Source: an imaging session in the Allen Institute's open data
# A small turn of the eye hands a picture to different neurons in mouse visual cortex

Two neurons lie about 70 micrometres apart in the upper layers of a mouse's primary visual cortex. Both answer the same photograph, but they take turns. With the eye turned slightly one way, one of them answered all 33 flashes of the picture and its neighbour answered one. With the eye a few degrees the other way, the neighbour answered 43 of 44 flashes and the first neuron answered none. The mouse was running and working for water throughout, and its pupil was the same size.

Seen without the eye, these are two unreliable cells that seem to inhibit each other. Seen with the eye, they are two very dependable detectors. Milder versions of that pattern run through this session. Several neurons that appear to prefer rest, to tire, or to fire at random are probably reporting where the picture fell on the retina. Gaze helps choose which cells answer a picture, and running roughly doubles the chance that they do.

## The circuit and the experiment

Excitatory neurons in layer 2/3 of primary visual cortex combine input from layer 4 and pass the result to higher visual areas. Each looks at a patch of the retinal image, its receptive field. Strong local inhibition keeps most of them silent most of the time, and a natural scene is carried by a few active cells (Yoshida and Ohki, 2020). Fixing a mouse's head does not fix that scene on its retina. The eyes still make quick, mostly horizontal movements, typically 6 to 7 degrees long (King and colleagues, 2023).

This Allen Institute recording follows 62 excitatory neurons, 175 micrometres deep, in one 100-day-old female mouse. The cells carry the calcium indicator GCaMP6f. Their activity appears as transients, brief rises in fluorescence measured as a percentage of the resting level (ΔF/F). A neuron "answers" a flash here if a transient of at least 20% peaks 0.1 to 0.5 seconds after the flash begins. Isolated spikes probably often go unseen.

For an hour, one of eight photographs flashed for a quarter of a second every 0.75 seconds. The mouse earned water by licking when the photograph changed, and occasionally a flash was left out. This was its third session with these pictures, after training on another set. Five minutes of grey screen came before and after the task, and ten repeats of a 30-second film ended the session.

Gaze angles below rest on an assumed eye geometry, so their scale is approximate and may be too small. Zero is the eye's usual position while the mouse worked.

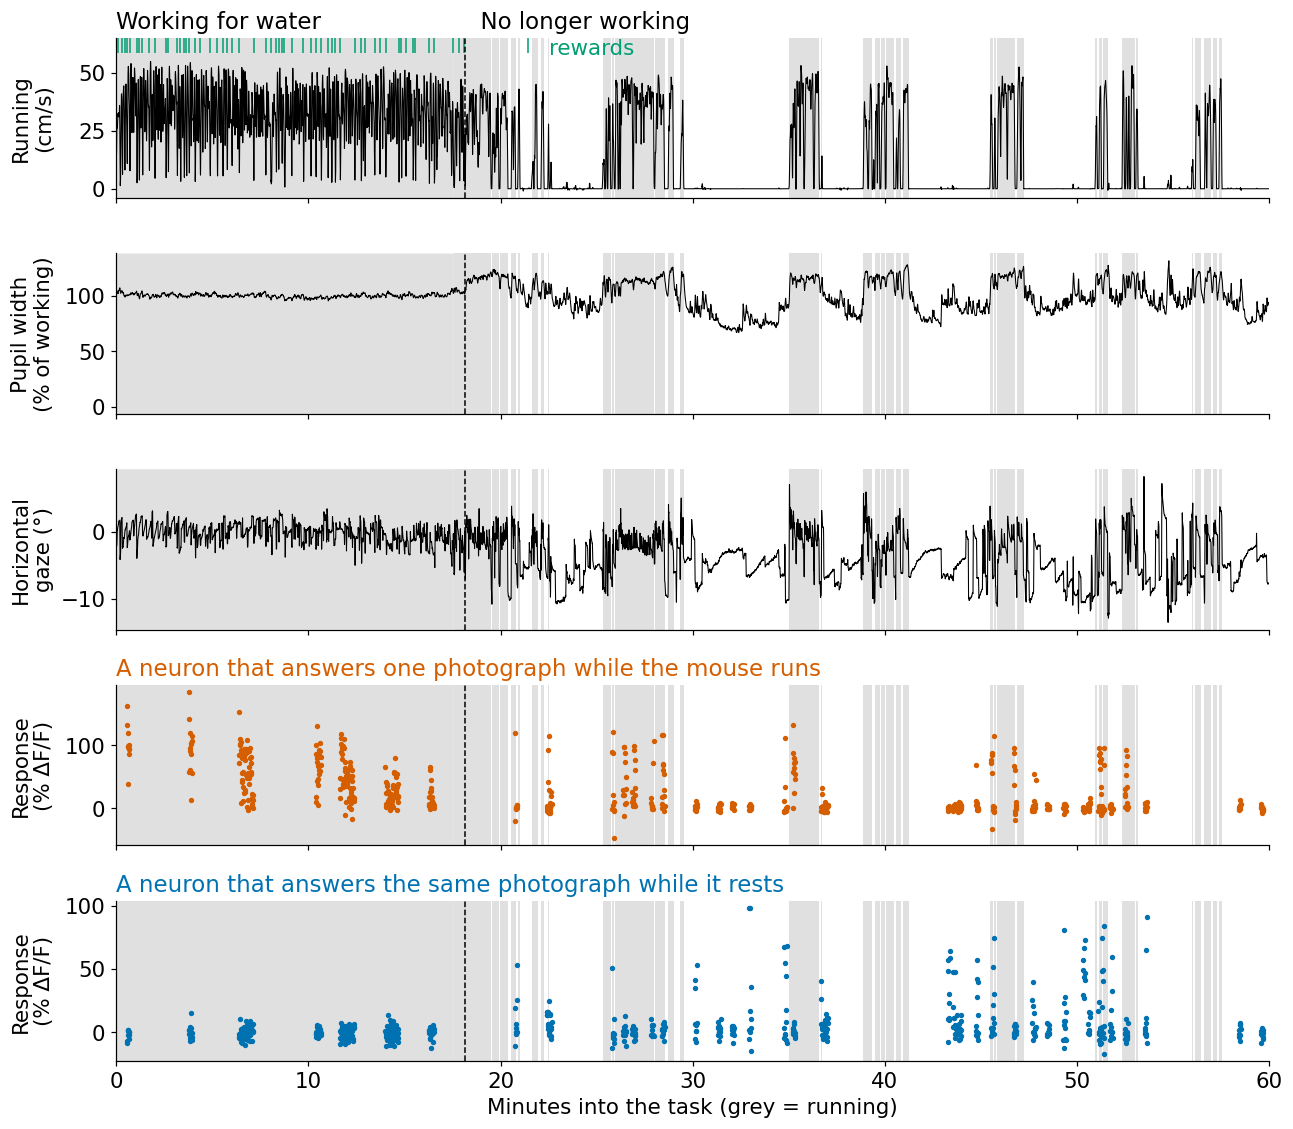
The mouse divided the hour in a useful way. For 18 minutes it ran almost constantly and caught 52 of 54 changes, although it also often licked too early. Then it quit abruptly and caught only 1 of the remaining 235. As it quit, its pupil widened by 15% with little change in running speed. Afterwards it alternated between running and rest. The same neurons were therefore seen during working, running without working, and resting. At rest, the eye typically lay about 5 degrees to one side of its running position.

## 1. A picture is carried by very few cells

On an average flash, one of the 62 neurons answered. On 38% of flashes none did. The median neuron produced 0.7 transients a minute during the task, and six neurons produced half of the session's 7,410 transients. The median transient reached 44% ΔF/F, but one in a hundred exceeded about 475%. Large isolated transients lasted about a quarter of a second at half height.

Twenty-seven neurons were clearly image-driven, meaning that they answered one photograph at least 15 times and favoured it more than shuffled picture labels would allow. Even these looked unreliable: the median one answered only 8% of the flashes of its best photograph. The most dependable twelve typically reached half their peak 0.16 seconds after the picture appeared.

Such sparseness is the standard result for this layer. It probably arises because a cell crosses threshold only when a picture closely fits its receptive field, with the long tail of large transients reflecting bursts. The next finding shows how close that fit must be.

## 2. Most image-driven neurons answer within a window of gaze

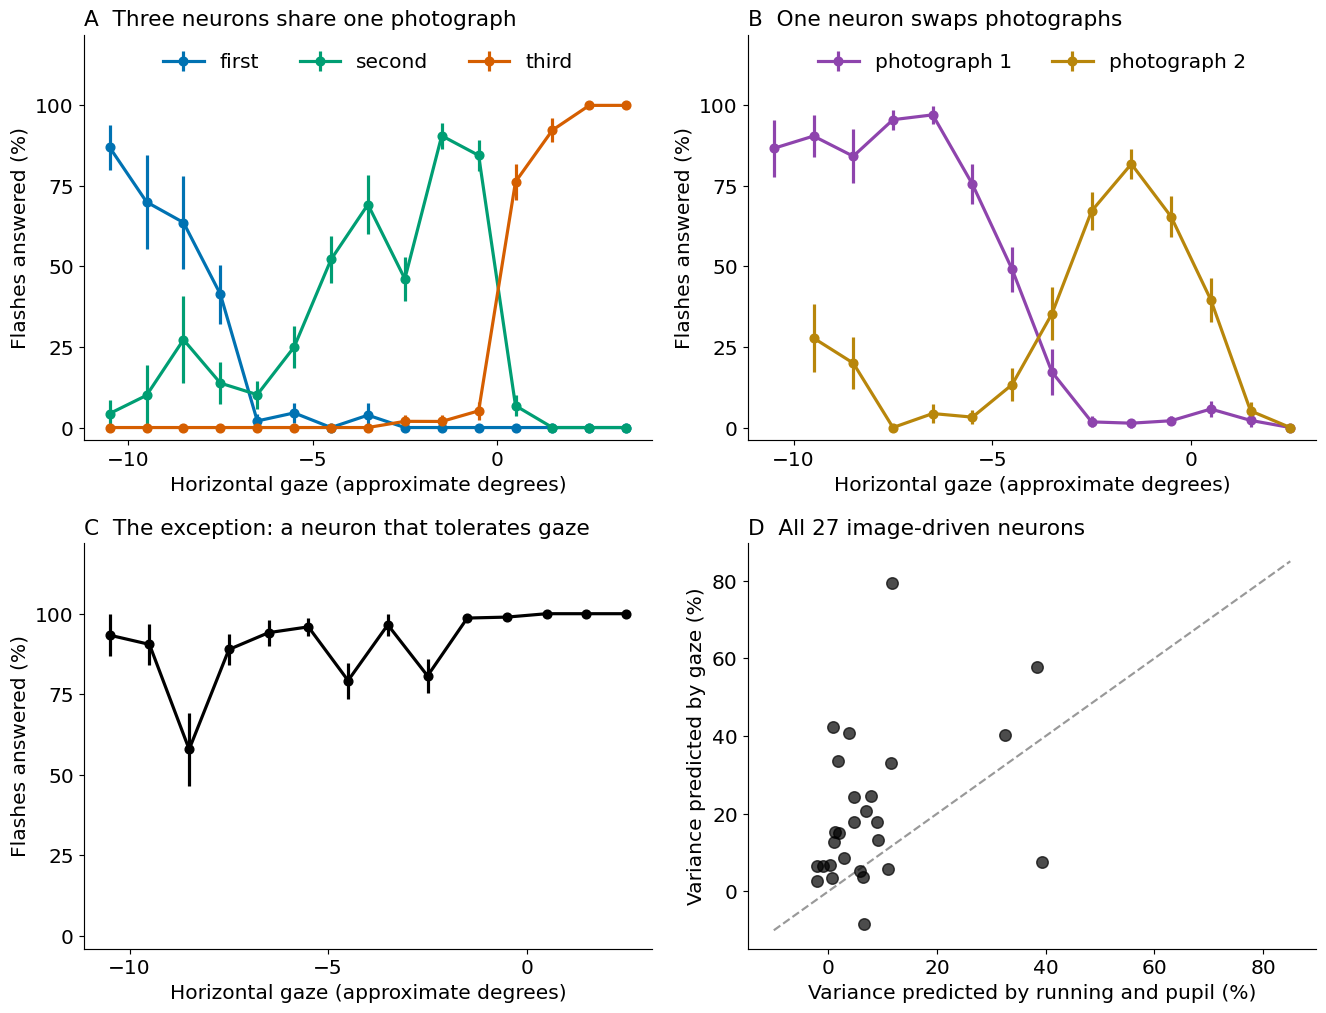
Panel A shows three neurons that favour the same photograph and divide the range of gaze among them. The second and third are the pair described at the start, the clearest case in the session. The third goes from answering 5% of flashes to answering 76% between neighbouring one-degree steps of gaze, while the second falls from 84% to 7%. While the mouse ran and worked, their responses had a correlation of −0.67. With the effect of gaze removed, little of it remained. Their apparent rivalry needs no connection between them.

Gaze predicted responses better than chance in 26 of the 27 image-driven neurons, judged on stretches of the session withheld from the prediction. In 21 it did so beyond what working, running and resting could explain. It accounted for a median 15% of the flash-to-flash variance, and for 80% in the best cell (panel D). Running speed and pupil size together accounted for 5%, displacement of the brain for 3%, and time in the session for under 2%. Gaze beat running and pupil in 22 of the 27 cells. Most of the variance in a typical cell remains unexplained, and some of it is measurement noise.

One neuron shows what kind of effect this is (panel B). With the eye 6 to 9 degrees to the resting side, it answered one photograph on 94% of flashes and a second photograph on 6%. With the eye only 1 to 3 degrees to that side, the figures were 2% and 75%. The mouse was mostly running in the second case, but resting flashes alone also showed the reversal (0% and 33%). A general change in excitability, or a cell slipping out of focus, would raise or lower both responses together. A reversal points to different parts of the pictures sliding into the receptive field.

The probable mechanism is ordinary spatial selectivity sharpened by the spike threshold. Synaptic input may change smoothly as an edge moves across the receptive field, while the output jumps from nothing to a burst. Receptive fields were not mapped here, so this is an inference.

There was one clear exception (panel C). The most reliable neuron answered 617 of 663 flashes of its photograph, across some 14 degrees of gaze, and under 1% of flashes of the others. It may tolerate shifts in position as a classical complex cell does. It may instead be looking at a long horizontal feature that a sideways shift hardly changes.

## 3. One eye movement changes the active population

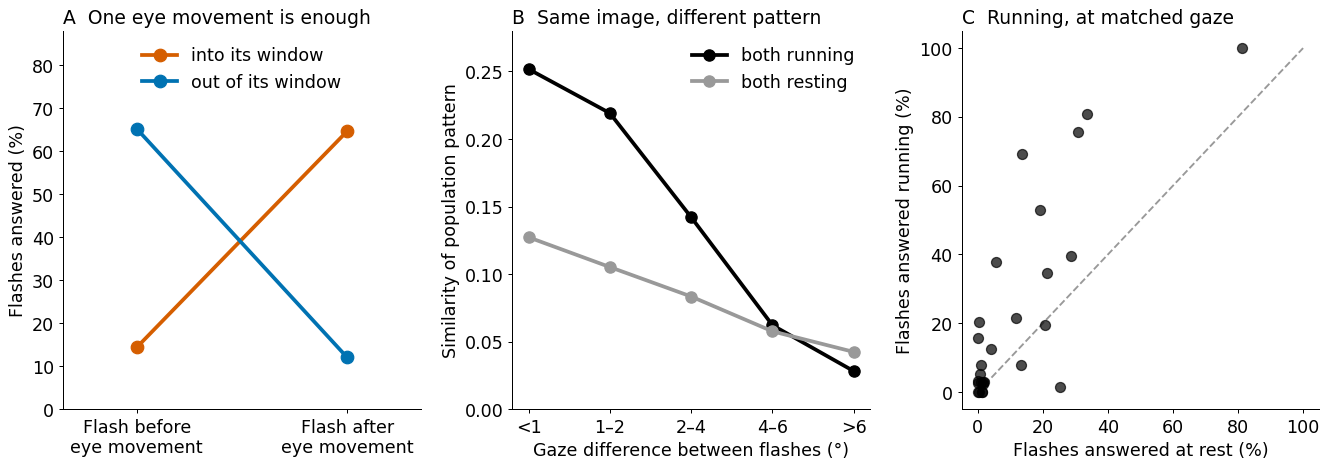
The handover takes no more than one flash. Sometimes the eye moved by over 1.5 degrees between two flashes of the same picture while the mouse kept running or kept resting. For a neuron favouring that picture, about one such movement in five crossed well into or out of its window, as defined from other stretches of the session. Going in, the chance of an answer rose from 14% to 65% (167 cases; panel A). Going out, it fell from 65% to 12% (141 cases). A burst triggered by the movement itself would not explain both directions.

The whole population shows the consequence (panel B). During running, two showings of the same photograph evoked patterns with a similarity of 0.25, on a scale where 1 is identical, if gaze differed by less than a degree. Similarity fell to 0.14 at 2 to 4 degrees and 0.03 beyond 6 degrees. It also fell at rest, from 0.13 to 0.04. This patch of cortex seems to describe the retinal image, with little sign of correcting for the eye.

That poses a problem for an animal asked to report changes, because an eye movement also changes which cells fire. Whether the mouse was fooled is unclear. It licked at 7 of 37 unchanged pictures that followed an eye movement (19%), against 12% of those that did not, a difference within chance (p = 0.2). But it licked after 4 of the 11 movements larger than 3 degrees, a hint of confusion. A reasonable guess is that later areas pool over many gaze windows, or discount changes that accompany an eye movement.

## 4. Running both moves the eye and strengthens responses

At first sight, running and rest use different neurons. The two cells at the bottom of the first figure favour the same photograph. After the mouse quit, one answered 74% of its flashes during running and 3% at rest. The other answered 1% and 23%. In all, 17 of the 27 neurons differed more than threefold between the states, where chance gave about four. Ten favoured running and seven favoured rest, although several of the seven fired too rarely to be convincing individually.

It would be natural to conclude that running inhibits those seven. But at the gaze positions shared by both states, six of them were nearly silent whether the mouse ran or not. Their windows lie where the eye almost never goes during running, so gaze could explain their preference, though inhibition there remains untested. The seventh kept its preference for rest when horizontal gaze was matched, and it too was nearly silent once vertical gaze was matched as well.

A real effect of state remains (panel C above). At matched horizontal gaze, neurons answered 23% of flashes of their best picture during running and 12% at rest. Twenty cells rose and six fell (p = 0.001). Matching vertical gaze too gave 21% and 12%. Running and pupil size varied together, so this gain could belong to movement or to arousal.

Gaze alone also fails to explain why pictures were harder to identify at rest. A readout trained on the neurons during work named the photograph on 79% of withheld flashes, against a chance level of 12.5%. It scored 70% during later running, and still about 60% when the running mouse looked over 2.5 degrees to the resting side, so the handover between cells is only partial. At rest it scored 33%. Using only resting flashes with gaze near the running position raised this to just 39%, and retraining on rest gave 44%. The resting code was weaker as well as shifted.

Other work has established that locomotion strengthens visual responses. Changes in the activity of inhibitory interneurons are involved, though a simple release from inhibition does not explain all the results (Pakan and colleagues, 2016; Dipoppa and colleagues, 2018). The same circuitry probably supplies the gain seen here.

## 5. Responses adapt modestly but survive the hour, and the quitting

The first flash of a new photograph was the most effective. With gaze and running state matched, the chance of an answer fell from 21% on the first flash to 17% on the fifth to eleventh. Most of the decline had occurred by the second flash. Responses shrank by somewhere between a tenth, which is within chance, and about a third, depending on how calcium lingering from the previous flash is discounted. Peak fluorescence hardly changed. Short-term depression of the synapses carrying that picture is one possible cause of the decline.

Over the hour the population did not fade. In four successive stretches, the number of neurons answering each flash during running was 1.17, 1.04, 1.24 and 1.02. Nor did its overall activity register the collapse in performance. At matched gaze, image-driven neurons answered about 24% of flashes while the mouse ran and worked, and 21% while it ran and ignored the task (p = 0.7). The decision to stop responding was probably made beyond these cells.

Single neurons could still seem to habituate. One member of the opening pair fell from answering 73% of flashes in the first nine minutes to 28% in the next nine. Over the same time its partner rose from 26% to 52%, and typical gaze moved by about a degree in the partner's favour.

Not every change can be put down to the eye. The orange neuron in the first figure lost nearly half its response during the working period and later regained much of it, and gaze predicted at most about half of that loss. Another neuron answered 59 of 66 flashes during work, then none of 54 from about three minutes after quitting, with gaze and running matched. It may depend on engagement. Slow habituation or a drift in focus could produce the same result, since the mouse quit only once.

## 6. Activity without a stimulus belongs mostly to two cells

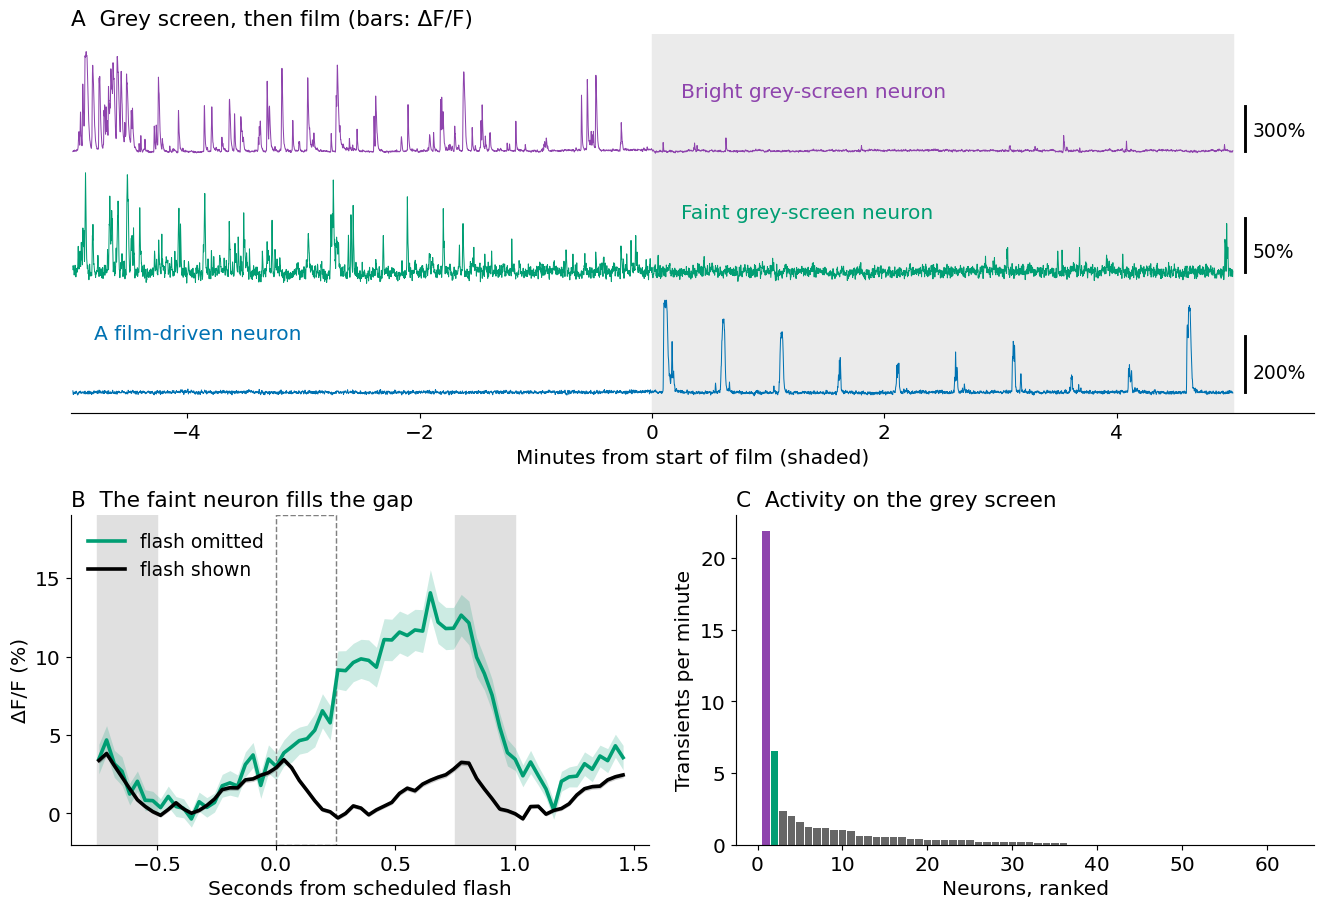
On the grey screen, the circuit did not idle through its picture responses. In nine and a half minutes, 26 of the 62 neurons produced no transient. They included seven of the twelve most dependable image-driven cells. A cell's rate on grey said little about its rate in the task (rank correlation 0.16). Neurons favouring the same photograph were not detectably more correlated on grey than other pairs, though so few events make this a weak test.

Instead, two neurons produced 58% of all grey-screen transients (panel C). They lie about 290 micrometres apart, yet fluctuated together, with a correlation of 0.43. This coupling came from the grey screen after the task, when both were more active during running. Before the task, with the mouse running steadily, the correlation was only 0.04.

Both nearly stopped during the film (panel A). The brighter one fell from 20 transients a minute on the preceding grey screen to 2.2, and the fainter from about 9 to about 1, although the fainter had begun to wane beforehand. The film came last, so neither was seen to recover. The other 60 neurons went the opposite way, from an average of 0.5 to 1.4. The mouse ran slightly more during the film, so rest does not explain the silence. The brighter cell was not suppressed by everything: it answered one photograph and fired in the gaps after several others.

The fainter cell gave the clearest response to omitted flashes (panel B); the brighter responded far less consistently. The fainter produced a transient after 28% of 188 omissions, against 5% of ordinary flashes. This could be mistaken for surprise. But its signal was already climbing before the flash was due. A picture cut the climb short, and an omission let it continue until the next picture arrived. Recovery from visual suppression could explain this. Electrical recordings in the same task likewise found that firing ramps through omissions without interruption (Nitzan and Buzsáki, 2025).

Cells suppressed by visual contrast are a known minority, and in this cortex many are inhibitory VIP interneurons (Millman and colleagues, 2020). The two here carry an excitatory genetic label, though their identity was not checked independently. A plausible guess is that they share an arousal-related drive, which patterned input overrides by recruiting inhibition.

## 7. The photographs do not predict which neurons the film recruits

Twenty-one neurons fired at repeatable moments of the film: 10 of the 27 image-driven cells and 11 of the other 35. Rates in the task and the film were almost unrelated (rank correlation 0.10). The neuron that answered its photograph most reliably of all had no repeatable transients in the film.

Gaze mattered less clearly here. With running state matched, the same moment of film evoked patterns with a similarity of 0.37 when gaze differed by less than 2 degrees, and 0.32 when it differed by more. Ten repeats make this only weak evidence. About a third of the cells left quiet by eight photographs were evidently able to respond, and had probably just not been shown the right feature in the right place.

## How far this reaches

These are 62 cells in one mouse, found because they were active, so the full population is probably sparser still. A few may be dendrites. The tissue drifted slowly during the session, which limits conclusions about gradual change but cannot explain switches between consecutive flashes. A weak signal shared by all cells, including stray light from the screen, was removed, so faint activity common to the whole population would be missed.

The eye was observed and not controlled. The decisive experiment would shift the picture by a few degrees while the eye stayed still. If the account given here is right, that should pass the response from one neighbouring neuron to the other, just as the mouse's own eye movements did.

